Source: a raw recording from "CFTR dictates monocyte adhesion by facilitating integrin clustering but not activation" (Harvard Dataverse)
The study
The authors examine how the chloride channel CFTR, mutated in cystic fibrosis, affects monocyte adhesion and the integrins involved. Monocytes are filmed in a flow chamber with or without the chemokine CCL2 and with 0, 10 or 50 µM CFTR inhibitor, over three experiment days.

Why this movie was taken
It is one of many fields recorded for the adhesion assay, not chosen for what it shows, and may be uneventful. Condition: CCL2 plus 50 µM CFTR inhibitor (compound and timing not recorded); no addition during the movie is recorded. The paper describes a P-selectin and ICAM-1 coating. Cell source is not recorded for this assay; other folders use human blood monocytes. Transmitted light with DIC-like relief, no fluorescence; integrins are not labelled. Dark bands at top or bottom appear to be channel walls. Flow runs right to left (inferred from motion). One panel, 512 x 512 px, about 0.97 µm per pixel (inferred); 30 raw frames, 0.1 s apart (rate inferred), 0 to 2.9 s, fixed contrast, no registration. Shear stress and time since flow began are unknown; cell density differs between fields. 'Adherence' names the assay, not each cell's behaviour.

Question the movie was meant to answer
Under flow, which cells in this field stay in place and which move, and how, over about 3 s with CCL2 and the inhibitor?

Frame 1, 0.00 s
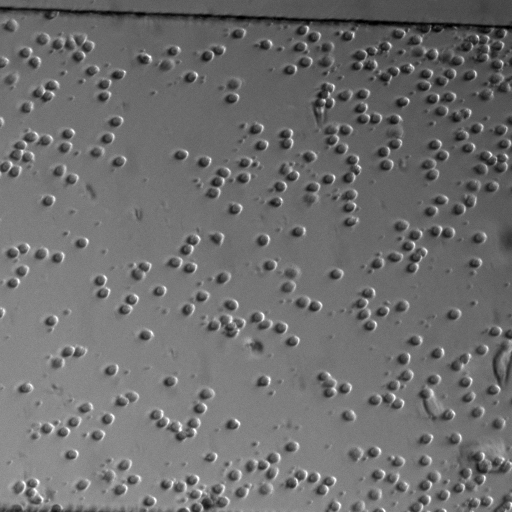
Monocytes sit in a flow chamber that stands in for an inflamed vessel wall, the paper describing a floor coated with P-selectin and ICAM-1. In other work, PSGL-1 on monocyte microvilli forms brief bonds with P-selectin, so the cell slows and rolls; CCL2 acting through CCR2 then switches β2 integrins such as LFA-1 and Mac-1 to a high-affinity state that grips ICAM-1 and arrests it. Drag from the flow constantly loads these bonds. Here CCL2 is present while CFTR is inhibited, so the test is whether cells hold, roll or drift when this chloride channel is blocked.

Several hundred cells already populate the floor, alone or in pairs, short chains and clumps, and more densely upstream. Most are compact and round, roughly 11 µm across, with no broad lamellipodia, so few if any have visibly spread; that fits rolling, recent arrest or simple settling equally well. A few blurred cells probably lie above the focal plane, perhaps carried in the stream or resting on others. The small bodies between cells may be platelets or fragments. Crowding alone does not show integrin-mediated adhesion: one still frame cannot separate held cells from slowly moving ones, so displacement over the next 3 s must do so.

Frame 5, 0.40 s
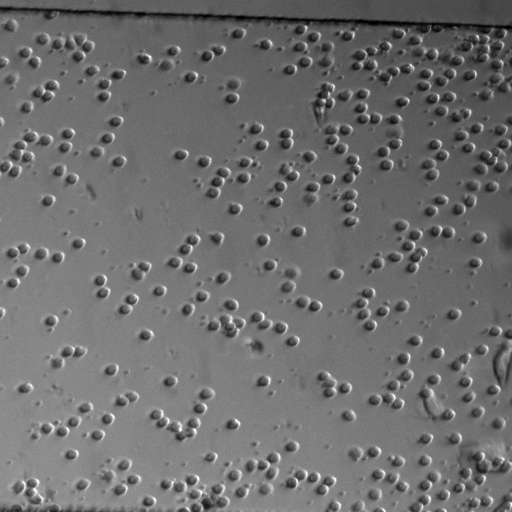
Nearly every monocyte holds its place against the flow over this 0.4 s, singly and within chains and clumps, so most are resisting drag at least briefly. A few do not: an isolated cell about midway across the channel, toward the downstream end, creeps some 3 µm downstream (roughly 8 µm/s), and one beside the upper wall advances about 2 µm. Both stay in focus and keep their round shape, which fits slow rolling, with bonds breaking at the rear as new ones form in front, probably P-selectin with PSGL-1. The frames do not resolve rotation, so slow sliding is also possible.

In the crowded upstream part, a cell resting against the upstream edge of a small cluster breaks away. It shifts less than 1 µm until 0.30 s, then at 0.40 s its outline fades and doubles, part at the old place and part some 8 µm along the cluster's flank, so it hopped while that frame was being exposed. No cell approaches from upstream; its own bonds probably failed together. Whether it is caught again is not yet clear.

The stationary majority could be held by integrin on ICAM-1, by selectin bonds between steps, or by nonspecific contact. With the inhibitor present, holding is evidently still possible, but 0.4 s cannot show firm arrest.

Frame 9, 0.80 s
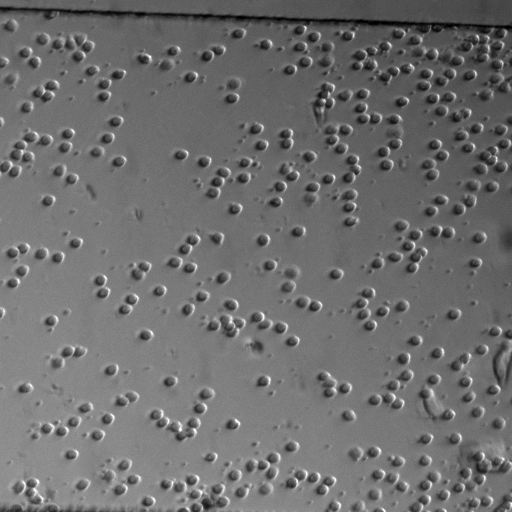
The cell that broke away in the crowded upstream part has now been caught again. By 0.50 s it is a sharp round cell on the flank of the same small cluster, about 8 µm from where it started and some 6 µm farther downstream, and through 0.80 s it shifts only about 1 µm. Contact with the cells of the cluster probably halted it. In other work, L-selectin on one leukocyte binds PSGL-1 on another and lets monocytes hold on to cells already attached [PMC6527602], but simple obstruction or a fresh bond to the coating would look the same. Holding for 0.3 s shows recapture, not lasting arrest.

The isolated cell midway across the channel advances another 3 µm or so at a similar pace, still round, which supports sustained slow rolling or sliding. A cell pressed against the lower wall creeps 1 to 2 µm, and the one beside the upper wall moves slightly. Nearly all the other monocytes stay put, so even with the inhibitor present most contacts resist drag over 0.8 s; which receptors hold them remains unresolved.

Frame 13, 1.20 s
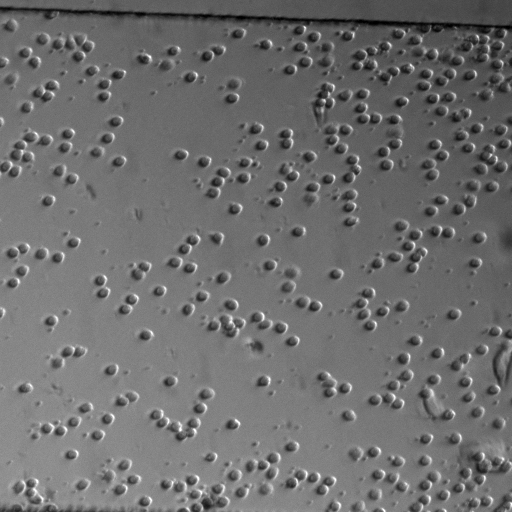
Most monocytes remain held for a second 0.4 s, while a small minority keeps slipping, so the field separates into resistant and weakly held cells rather than moving as a population. The isolated cell midway across the channel advances only about 2 µm, near 5 µm/s compared with roughly 8 earlier. It could be forming longer-lived or more numerous bonds, but uneven bond turnover in ordinary rolling would do the same. A lone cell at the lower wall, nearly still until now, covers about 3 µm downstream and remains round.

The recaptured cell in the crowded upstream part shifts about 3 µm downstream along the flank of its cluster while its neighbours stay put. Its new hold is therefore loose, more like handover between contacts than firm arrest. Pushing by flow around the cluster is equally possible.

No cell visibly spreads, and no held single cell clearly detaches. Holding has now lasted 1.2 s for most cells with CFTR inhibited, without identifying the receptor.

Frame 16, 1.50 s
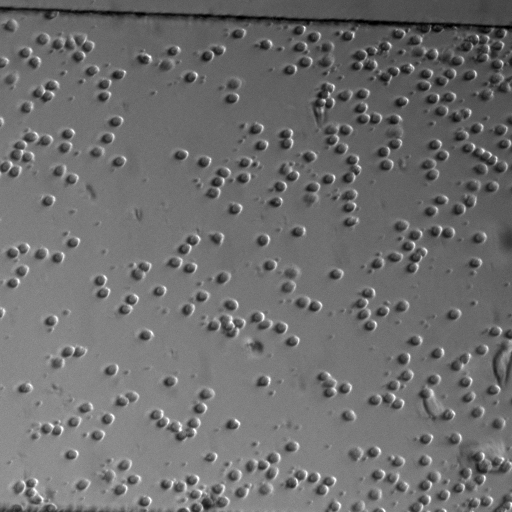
The loosely held cell on the flank of a small cluster in the crowded upstream part breaks away again, is carried downstream and is caught a second time. It edges about 2 µm until 1.40 s, when its outline softens, then shifts about 8 µm by 1.50 s (at least 80 µm/s) and sharpens between that cluster and the next cell downstream, forming a short chain. The two cells beside it stay put, so the weak link was probably this cell's own contacts. It goes round the cluster's edge, and the softening could mean a brief lift off the floor or simply motion during the exposure. Whether the coating or neighbouring cells now hold it is unclear.

The isolated cell midway across the channel has almost stopped, moving under 1 µm, which fits a pause between rolling steps or the start of arrest. Toward the downstream end, nearer the lower wall, another cell creeps about 3 µm and comes into contact with its neighbour. Most others still resist the flow.

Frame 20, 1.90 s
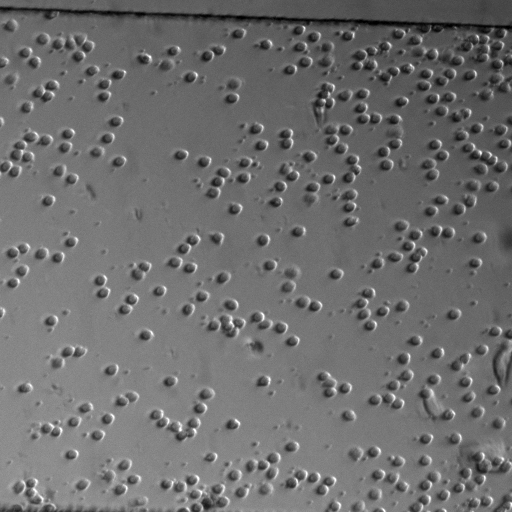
A weakly held monocyte now appears to be losing its grip. The lone cell at the lower wall creeps about 2 µm until 1.80 s, then at 1.90 s lies some 6 µm from its 1.50 s place with a softened, stretched outline. Its last bonds have probably failed faster than new ones formed, letting drag lift or sweep it. Motion during the exposure would also blur it, so release into the stream is not yet certain.

At the upstream edge nearer the upper wall, a cell that had shown only its margin hops about 5 µm into view, mainly between 1.50 and 1.80 s, and stops against a cell already on the floor. It arrives in steps along the floor, not from the free stream.

The isolated cell midway across the channel slips another 2 µm or so. Its near stop was therefore a pause, not arrest, which supports stepwise bond turnover. In the upstream chain, the twice-caught cell moves about 3 µm more alongside the next cell downstream, still sharply focused. That fits braking by the floor or by that neighbour.

Most cells keep their places for 1.9 s without visible spreading. Weak holding is thus confined to a few cells, and without a matched comparison it cannot be blamed on CFTR inhibition.

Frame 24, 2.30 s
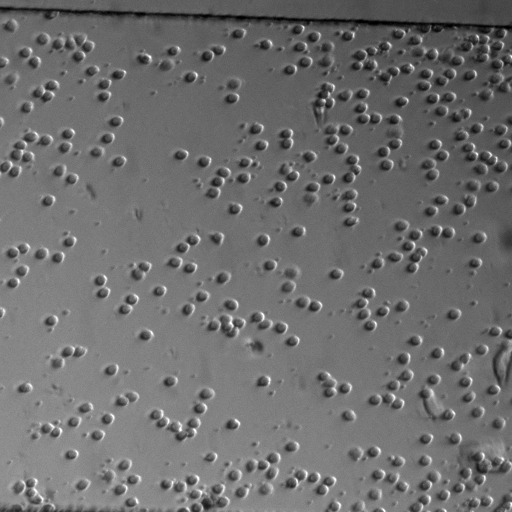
The monocyte at the lower wall has been caught again rather than lost. By 2.00 s it is compact and sharply focused about 10 µm downstream of its 1.80 s place, and it then moves only about 1 µm by 2.30 s, so this was one quick hop followed by renewed holding. In neutrophils rolling on P-selectin, the break of a single membrane tether throws the cell forward in a sudden small jump [PMC4928115]. Something similar is plausible here, although tethers are not visible and the wall could also have slowed it.

A cell that is not bound behaves quite differently: at 2.00 and 2.10 s one crosses nearly the whole field as a faint streak, covering about 0.3 mm in one frame (roughly 3 mm/s). The fluid above the floor is thus moving fast, and anything creeping at micrometres per second must be braked by the surface or by other cells.

The isolated cell midway across the channel continues under 2 µm in 0.4 s. In the upstream chain the twice-caught cell edges some 3 µm farther along the next cell, and a cell in a central pair slips about 1 µm. Nearly all others hold for 2.3 s with no visible spreading, and the receptors remain unidentified.

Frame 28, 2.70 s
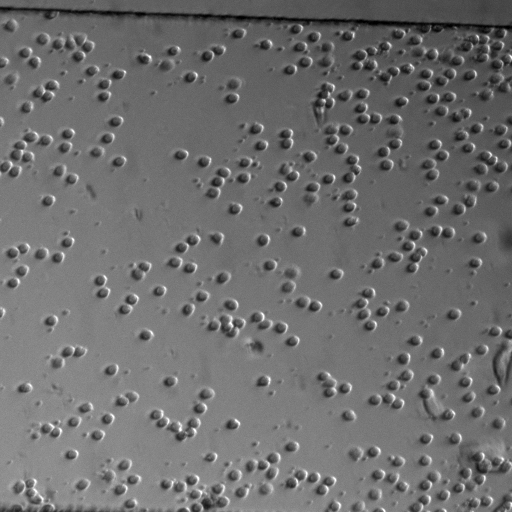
A monocyte in the crowded upstream part loses its hold completely, the first clear release in this movie. It is the small-chain member that had been edging along its downstream neighbour, the same cell that hopped round the cluster earlier. It is in place at 2.30 s and gone by 2.40 s, while the cells on either side stay put. In its stead a faint streak runs downstream from its former place, lengthens across most of the field at 2.50 s and reaches the downstream edge at 2.60 s. The cell therefore joins the free stream at about 3 mm/s, several hundred times faster than the creeping cells, and is not recaptured in view. Its earlier braking was temporary: drag probably broke its few remaining bonds, whether to the floor or to neighbours, before new ones formed.

The isolated cell midway across the channel and those beside the upper and lower walls creep only about 1 to 2 µm, still round, which fits continued bond turnover. Nearly all others hold. One release beside so many held cells shows uneven grip, and cannot by itself be ascribed to CFTR inhibition.

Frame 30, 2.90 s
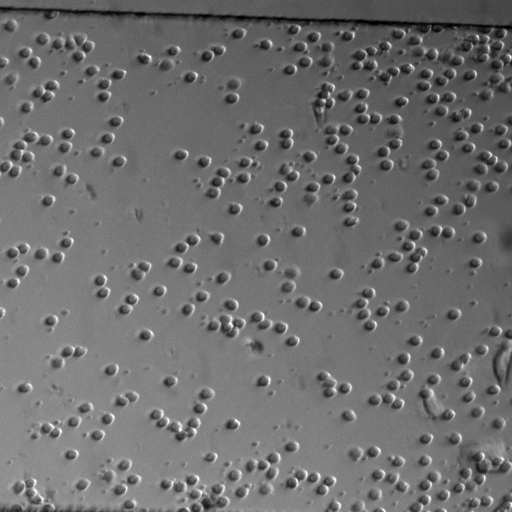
Almost every monocyte keeps its grip through these last 0.2 s, and the few slipping cells stay on the floor. The round cell beside the upper wall moves about 2 to 3 µm downstream, while the one at the lower wall and the isolated cell midway across the channel creep only about 1 µm or less. Such uneven progress fits successive bonds failing and re-forming, probably between P-selectin and PSGL-1, although sliding remains possible. I see no new release or capture.

Over 2.9 s, then, most cells in this field resist drag with CCL2 and the inhibitor present, a handful creep, and one clearly leaves. The holding cells show no visible spreading, so they could be integrin-arrested on ICAM-1, held by long-lived selectin bonds or stuck nonspecifically. Any cells already swept away before filming are missing from this count. Whether blocking CFTR weakens integrin-mediated arrest therefore requires matched fields without inhibitor and longer observation.

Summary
Monocytes resist flow through two cooperating systems. In other work, fast-turning P-selectin–PSGL-1 bonds let cells roll, and CCL2 signalling then activates β2 integrins that grip ICAM-1. Here, with CCL2 and the CFTR inhibitor, nearly all of some 320 monocytes keep their places from 0 to 2.9 s, still compact and round.

A small minority slips. The isolated cell midway across the channel creeps about 14 µm, averaging 5 µm/s. A lower-wall cell covers about 19 µm, half of it in one hop between 1.80 and 2.00 s, and an upper-wall cell about 8 µm. Another cell hops into view at the upstream edge at 1.50–1.80 s and stops against a neighbour.

One cell in the crowded upstream part starts at the upstream edge of a small cluster, hops to its flank at 0.40–0.50 s, hops round it at 1.40–1.50 s, edges along a downstream neighbour, and is released by 2.40 s. It leaves as a faint streak at about 3 mm/s. An unbound cell crosses at the same speed at 2.00–2.10 s, so even the creeping cells are strongly braked.

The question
The movie answers the descriptive question fairly clearly and the mechanistic one not at all. The great majority of monocytes stay put, roughly seven or eight creep or hop a few to about 19 µm while in focus, one hops and then leaves, and one passes without stopping. The creeping fits rolling, but rotation is unresolved, so sliding is possible. Staying put for 2.9 s does not prove integrin arrest; selectin bonds, neighbours or nonspecific sticking could also hold cells. The inhibitor evidently did not abolish holding, but without density-matched controls, known shear and a count of cells already lost, no effect of CFTR can be inferred.

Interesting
1. One monocyte passes between neighbours before being lost (0.40–0.50, 1.40–1.50, 2.40 s). Cell-to-cell contacts may give brief holds, perhaps through L-selectin and PSGL-1, as in secondary tethering of monocytes [PMC6527602]. The path is fairly certain, the receptors a guess. Blocking either molecule, or lowering cell density, would test this against simple obstruction.

2. A creeping cell near the downstream end stops on reaching its neighbour: it moves about 5 µm by 1.50 s, then under 2 µm by 2.90 s. Neighbours may stabilise weak cells by adhesion or by sheltering them from drag, yet the hopping cell was lost from a similar contact. The stop is clear, the cause is not. Comparing stopping rates of isolated and touching cells, with inert beads as neighbours, would separate these.

3. Crowded fields seem to hold more firmly. Over 2.1 s only about 2% of tracked cells here move more than 2 µm, and 5% in another crowded field given CCL2 and inhibitor, against 29% in a sparse field of that condition, 30–37% in two sparse fields without either, and 53% in one with inhibitor alone. Time since flow began, uneven coating or mutual sheltering could each explain this, and these are single fields. It does mean that a CFTR comparison needs fields matched for density; following one field as it fills would test the link.

